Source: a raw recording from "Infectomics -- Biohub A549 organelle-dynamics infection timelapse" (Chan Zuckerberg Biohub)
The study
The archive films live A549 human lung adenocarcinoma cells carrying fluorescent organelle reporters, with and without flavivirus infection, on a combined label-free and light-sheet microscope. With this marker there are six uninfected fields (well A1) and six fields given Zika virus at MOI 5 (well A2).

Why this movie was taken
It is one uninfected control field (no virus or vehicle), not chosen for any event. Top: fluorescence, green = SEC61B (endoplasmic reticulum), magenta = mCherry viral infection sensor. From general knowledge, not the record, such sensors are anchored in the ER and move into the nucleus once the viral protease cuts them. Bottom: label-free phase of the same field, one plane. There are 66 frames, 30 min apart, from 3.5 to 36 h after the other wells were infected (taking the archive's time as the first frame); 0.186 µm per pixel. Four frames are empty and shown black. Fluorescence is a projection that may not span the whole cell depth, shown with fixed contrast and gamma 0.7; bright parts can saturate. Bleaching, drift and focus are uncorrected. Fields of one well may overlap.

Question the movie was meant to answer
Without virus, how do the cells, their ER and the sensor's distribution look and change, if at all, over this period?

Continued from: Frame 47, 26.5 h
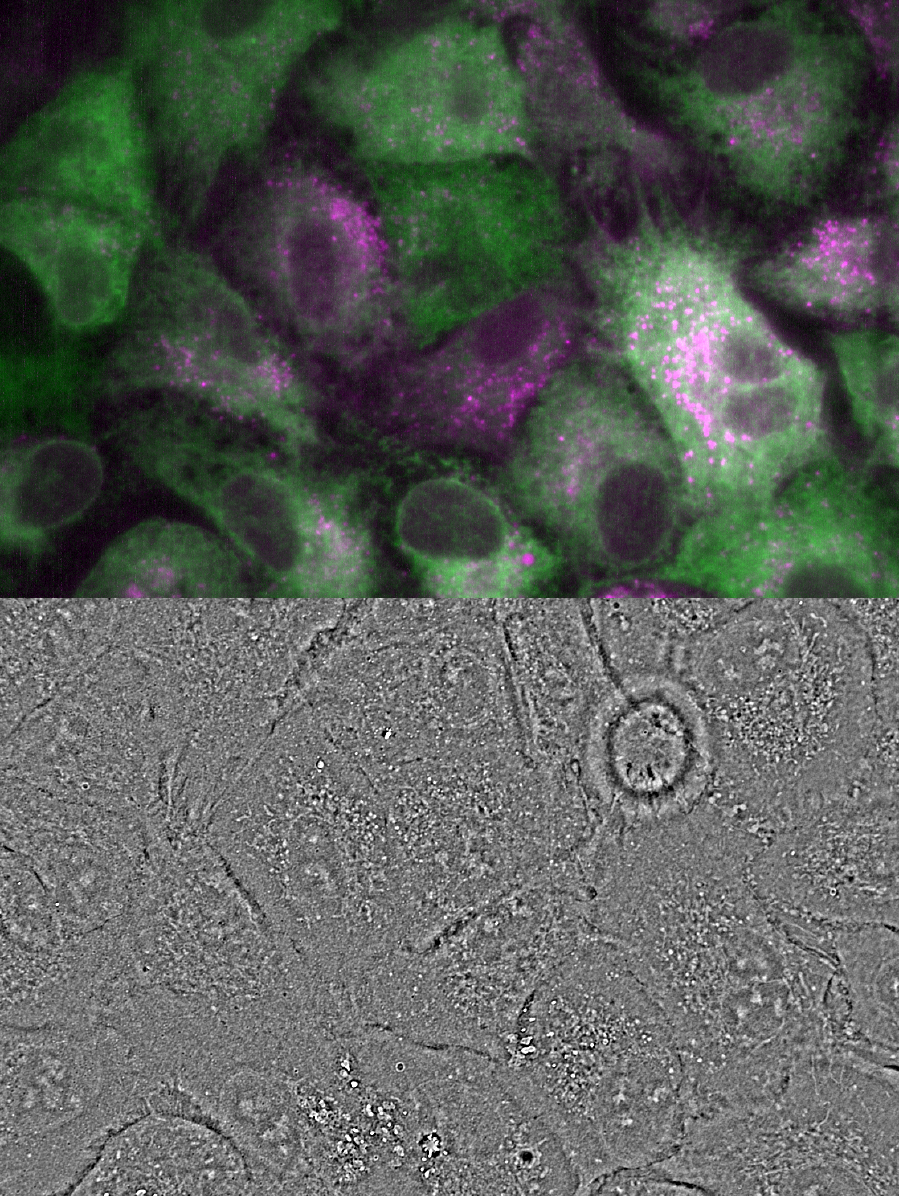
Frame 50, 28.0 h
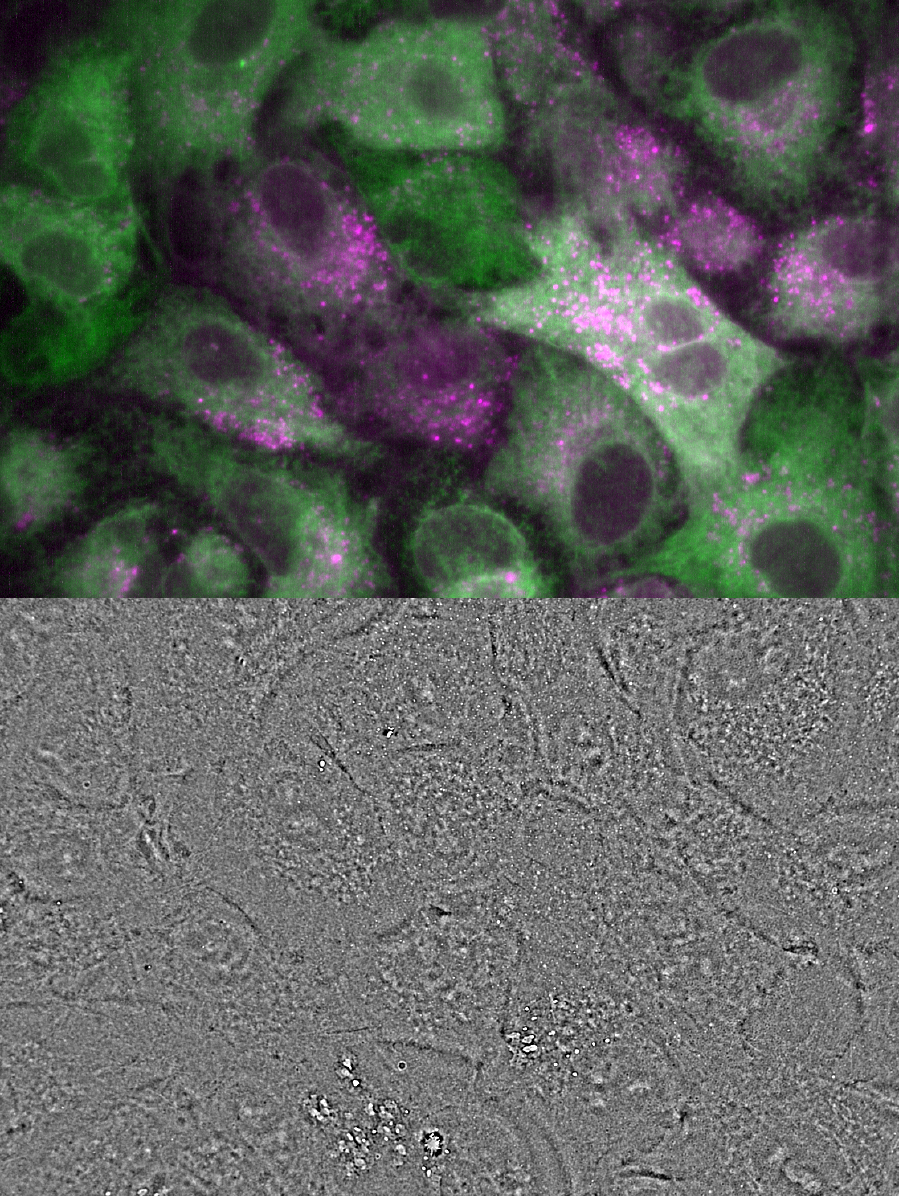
The rounded sensor-rich cell from the top was indeed in mitosis. Its single sphere is replaced by 27.0 h with a smaller rounded body and a second phase-thick body above it, probably daughters, which flatten by 28.0 h. Anaphase and furrowing would again fit within 30 min. The lower one returns to the imaged depth as a compact, puncta-rich cell, so rising out of that depth, not death, best explains the dark sphere.

A second cell at lower left rounds and blebs by 27.0 h, with ER ringing a dark centre; two adjacent ER-rich bodies follow by 28.0 h, so it probably divided too. A left-edge cell is briefly thick and blebbing at 27.5 h, with no division resolved.

The binucleate cell turns, extending a point between neighbours while its nuclei travel about 15 µm behind the puncta, seam intact. Left of centre, a nucleus moves about 10 µm upward as its puncta shift below, reversing that cell's layout again. Nuclear rims sharpen without a general nuclear sensor rise.

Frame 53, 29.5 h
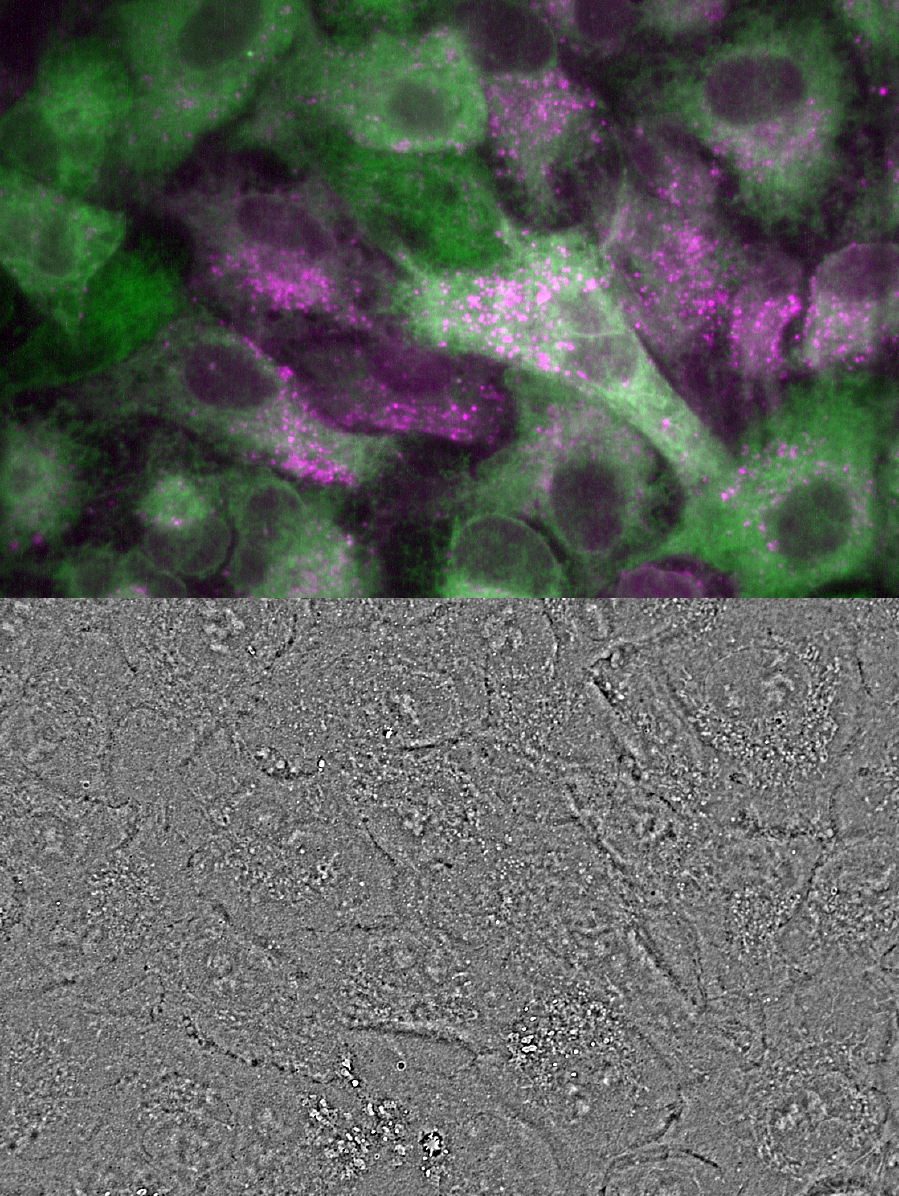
The binucleate cell keeps migrating, drawing its rear in as its front has advanced. Its nuclei travel about 16 µm behind the sensor puncta, roughly half of it after 29.0 h, just as the broad rear narrows to a thin tail that still reaches the lower-right neighbour. Loss of rear adhesion under actomyosin tension is the likely cause, though pressure from neighbours could help. The SEC61B seam stays intact throughout, further supporting two nuclei in one cell.

The two sensor-rich daughters beside it use the vacated side to re-spread. The lower one regains a distinct nuclear rim by 29.0 h, its puncta then gathering into a crescent against the right-hand cell, while puncta of the other spread down along the binucleate cell. At lower left, SEC61B again outlines nuclei in the recently divided bodies, supporting division there.

Left of centre, puncta swing from the nucleus's flank to beneath it as the nucleus flattens sideways, probably through microtubule repositioning. Nuclear sensor shows no general rise, even after these divisions.

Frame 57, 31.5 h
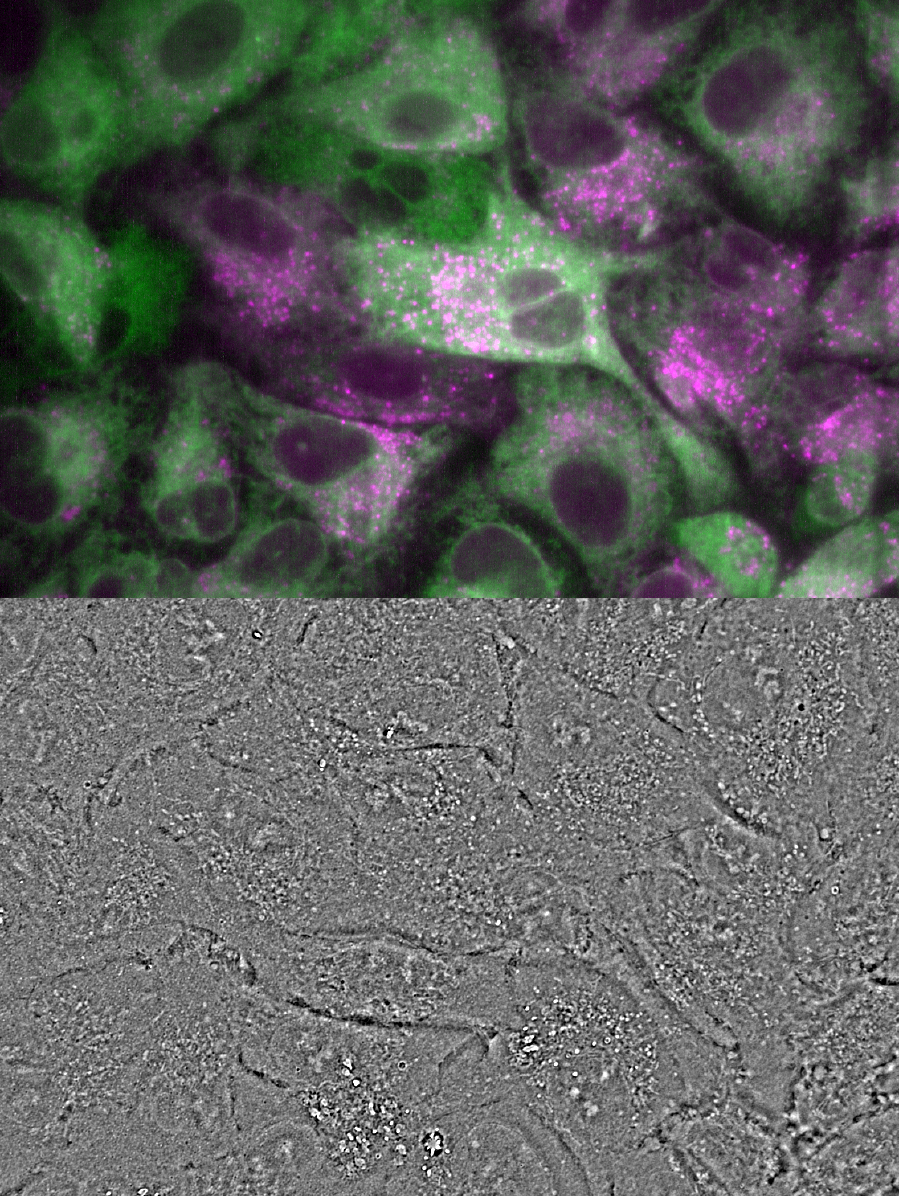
Another uninfected cell divides: the SEC61B-bright cell at lower right still has a nuclear rim at 30.0 h, loses it by 30.5 h with sensor puncta around an ER-poor centre, and by 31.0 h is two compact bodies with thick phase borders. The centre is probably the chromosome and spindle region, and anaphase and furrowing again fit within 30 min. Both daughters remain compact and ER-dense.

The binucleate cell broadens its front and its nuclei move about 10 µm, yet its thin tail stays attached, so release of the rear lags well behind advance of the front. The SEC61B seam tilts but stays intact.

Two sensor-rich cells, one at the top and one left of centre, each move their nuclei about 18 µm behind their puncta, mostly after 30.0 h, consistent with front-led polarity. The sensor-poor cell above the binucleate one is the lobed-nucleus cell followed since the start: it shows several ER-free profiles as the lobes of its nucleus come back into view from beneath SEC61B haze.

Nuclear sensor still varies by cell, without a general rise.

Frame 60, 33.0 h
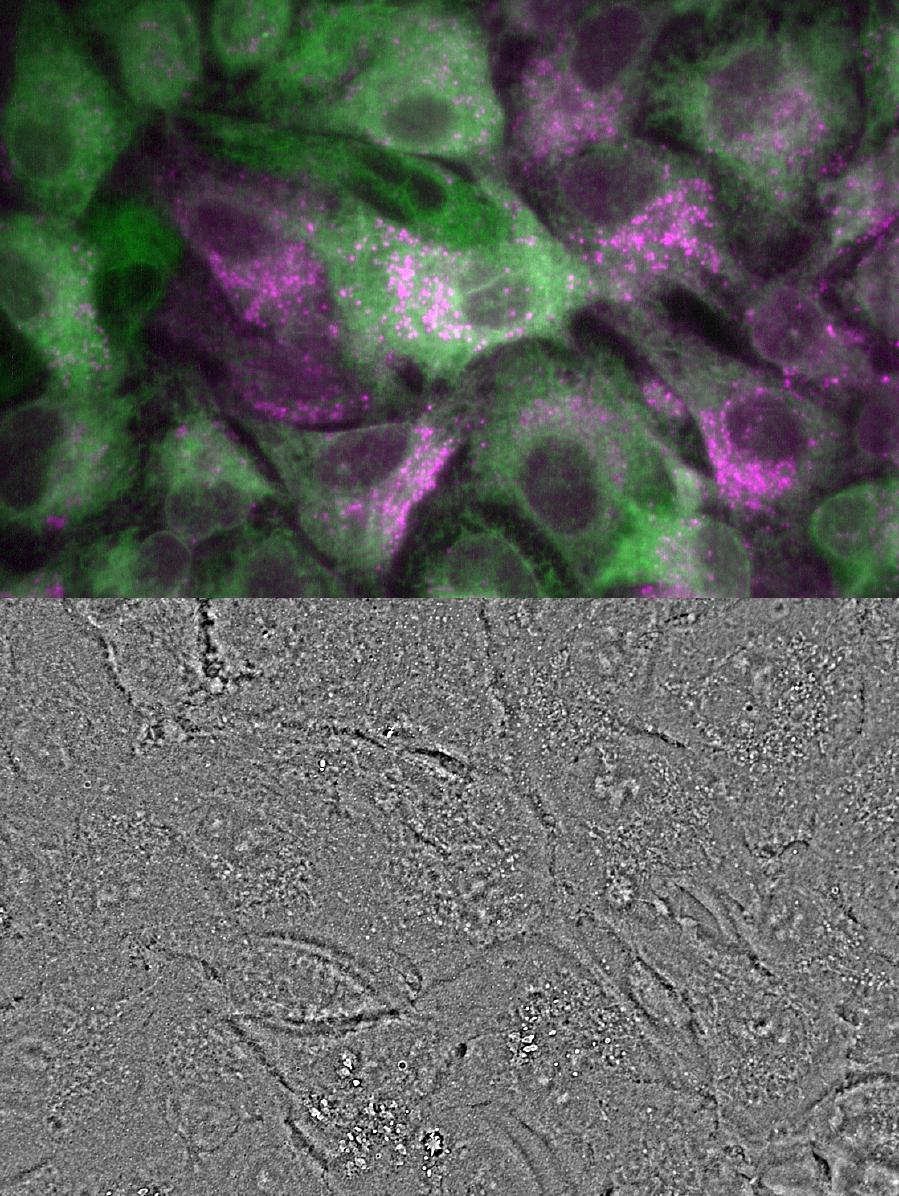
The binucleate cell is finally releasing its rear. The tail thins to a thread by 32.5 h, and by 33.0 h the cell body has rounded off, leaving a SEC61B-rich patch that seems isolated beside the lower-right neighbour. The tail has probably snapped under actomyosin tension, leaving membrane behind, though a strand too thin to see could remain. The nuclei advance about 9 µm, seam intact.

At upper left, a SEC61B-positive cell still flat at 32.0 h has a thick phase border at 32.5 h and is two bodies with a boundary between them by 33.0 h, another fast division. At lower right, the earlier left daughter flattens by 32.0 h and regains a nuclear outline.

The right-hand sensor-rich cell moves toward the lower right, its puncta gathered ahead of the nucleus, while a gap opens behind it. The sensor-poor, lobed-nucleus cell stretches into a spindle and the lobes of its nucleus elongate with it, as they did when the same cell was stretched around 11 h.

Nuclear sensor shows no general rise.

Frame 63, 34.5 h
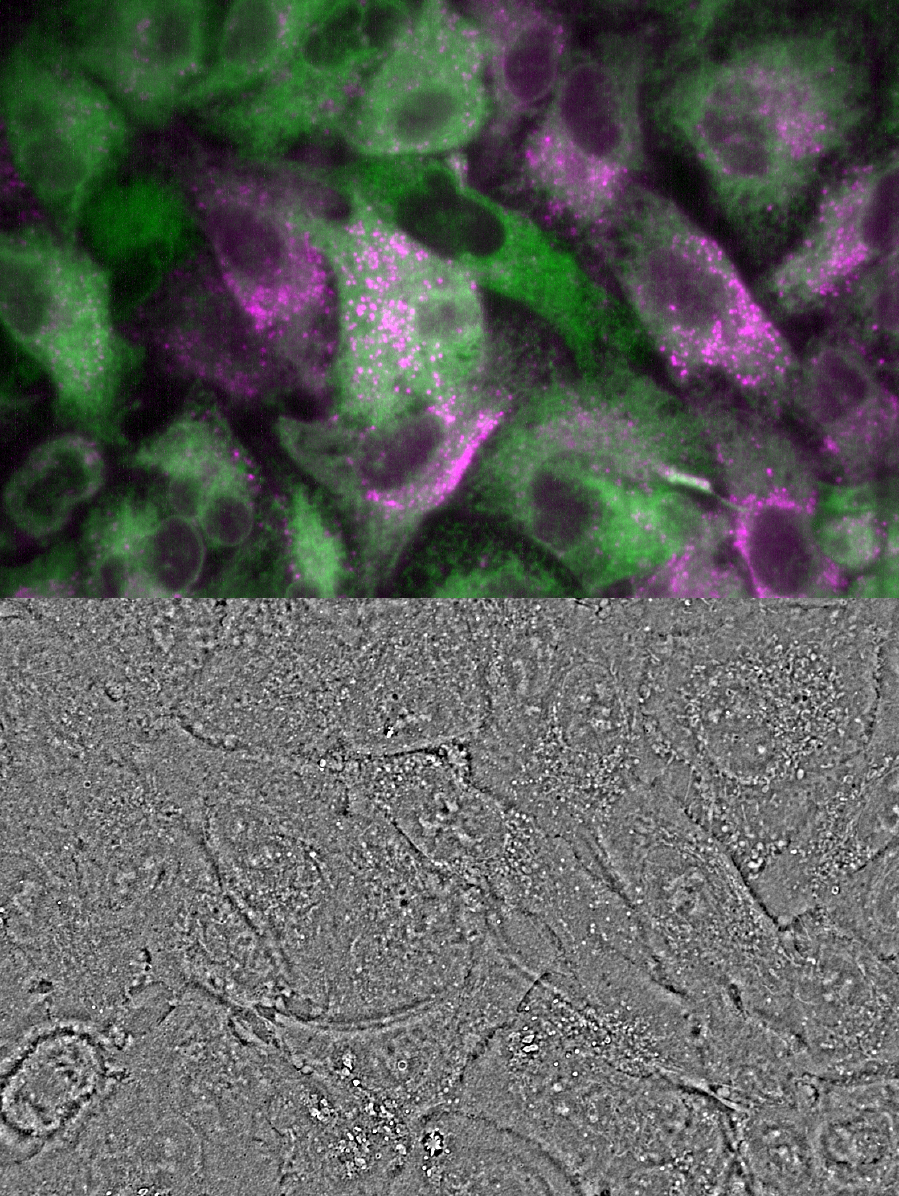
The sensor-poor, lobed-nucleus cell, now SEC61B-bright, has pulled free and crawled past the binucleate cell. Its long rear tail withdraws by 34.0 h, and its front reaches the lower right while the nucleus follows by about 9 µm. Its large nucleus is again clearly lobed, so this shape has survived a full day of stretching and migration and is probably a stable feature of the cell. As it passes, the binucleate cell's pointed rear retracts about 16 µm, mostly after 34.0 h, probably through adhesion release; its SEC61B seam is blurred.

The SEC61B-rich patch left near the binucleate cell's former tail condenses into a rod, joined by a thread to the lower-right sensor-rich cell, so it may be that cell's process, or a tail remnant stuck to it. That cell's nucleus travels about 20 µm downward, and the right-hand sensor-rich cell keeps pace behind it.

At lower left, a flat cell rounds abruptly after 34.0 h, ER surrounding an irregular dark centre, probably in mitosis. The upper-left daughters have flattened and regained nuclear rims. Nuclear sensor shows no general rise.

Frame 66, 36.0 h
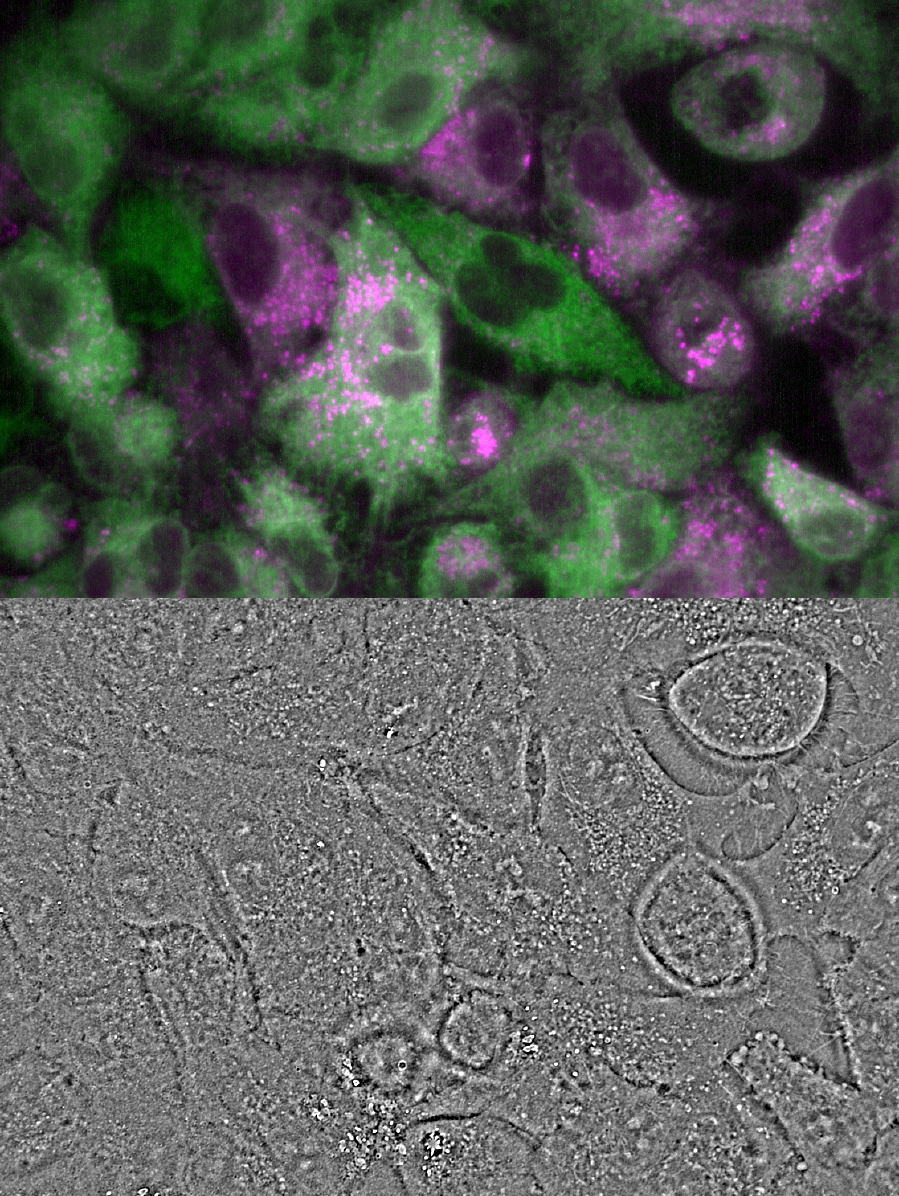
A cluster of cells enters or completes mitosis as the record ends. The upper-right SEC61B-positive cell stays flat until 35.5 h, then by 36.0 h rounds up around an irregular dark centre, with radial retraction fibres still reaching the substrate. The right-hand sensor-rich cell shows an intermediate step: at 35.5 h strands cut into its nuclear region, probably envelope deformation or breakdown, and by 36.0 h it is a sphere with puncta across its middle. Rounding reopens gaps in the sheet.

The sensor-rich cell below the binucleate one compacts at 35.5 h, and two phase-thick bodies lie there by 36.0 h, probably daughters, although only one shows clear sensor. At lower left, the rounded cell flattens by 35.0 h and two ER-rich bodies are there later, suggesting division.

The binucleate cell's SEC61B seam is clear again. The SEC61B-rich rod is gone by 35.0 h, better fitting a transient process.

Across the movie, uninfected cells remodel ER and redistribute puncta through migration and mitosis. Sensor over the cell area has risen about 1.6-fold while SEC61B fell by about a fifth; nuclei share only a small, temporary part of that rise.

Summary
These A549 cells form a mobile, dividing sheet whose ER is continually reshaped by both activities. SEC61B marks ER that is densest beside the nucleus, thins toward the margins and outlines the nuclear envelope. The sensor lies mostly in perinuclear puncta, probably lysosomes or aggregates, with a faint diffuse nuclear pool in some cells.

From 3.5 to 6.5 h, cells spread and closed gaps. From 7.5 h, roughly ten probable divisions occurred, with clusters at 7.5–10, 26.5–28 and 31–36 h. Cells lost the nuclear rim, rounded with ER around a cleared centre, and often became two bodies by the next frame. SEC61B-lined nuclei returned in about 0.5–2 h, so ER rewraps chromatin quickly, although some nuclei stayed lobed for hours.

Between divisions, cells migrated, reversed and released their rears, while nuclei deformed and recovered. One cell kept a deeply lobed nucleus from first frame to last. By 36.0 h the sheet was more crowded and two cells were rounded, apparently in mitosis.

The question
The movie answers this partly. Without virus, the ER changed with migration and mitosis, and interphase cells still showed mesh and nuclear rims late on (9.5, 19.5, 36.0 h). Sensor puncta regrouped repeatedly but stayed mostly perinuclear. Sensor over the cell area rose about 1.6-fold, mostly from 14.5 to 20 h and again after 27 h, while SEC61B fell by about a fifth; two other fields of this well rose similarly. Sensor build-up, entry of sensor-rich cells and imaging steps could all contribute. Nuclear sensor differed between cells from 3.5 h, rose modestly in several at 14.5–20 h with the rest of the cell, and was close to its start again by 25 h. Much of the apparent nuclear change elsewhere was SEC61B haze thickening or thinning over nuclei. A faint nuclear signal is therefore not proof of infection; in one infected field many nuclei became their cell's brightest sensor structure from about 18 h, which no nucleus here clearly did.

Focus and background varied (steps at 9.5 and 18.5 h, fluorescence out of focus at 25.5 h), the projection may miss cell depth, cells entered and left view, and only a handful of nuclei were followed. Fields of one well may overlap, so they cannot set a false-positive rate.

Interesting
1. Sensor puncta often lead the nucleus, and some swing round it before the cell reverses (left of centre, 17.5–21.5 h). They may report microtubule or centrosome orientation. The pattern is fairly sure, the mechanism a guess. Label centrosomes and lysosomes, track at 2–5 min, and perturb microtubules or dynein.

2. A large sensor body with a dark phase counterpart, present in a mother at 7.5 h, was in only one daughter by 9.0–9.5 h. It could be an enlarged lysosome or protein inclusion inherited asymmetrically. This is only moderately sure: it was not resolved during division, and it later left view before a similar body reappeared. Test with LAMP1 and aggregate markers, z-stacks, and scoring of many divisions.

3. A puncta-rich cell with two nuclei separated by a SEC61B seam migrated from about 24 to 36 h without dividing. It may be a product of failed cytokinesis, with cell-cycle arrest possible. Binucleation is likely, origin and arrest unknown. Test with a DNA dye, FUCCI and longer tracking, comparing puncta with mononucleate cells.

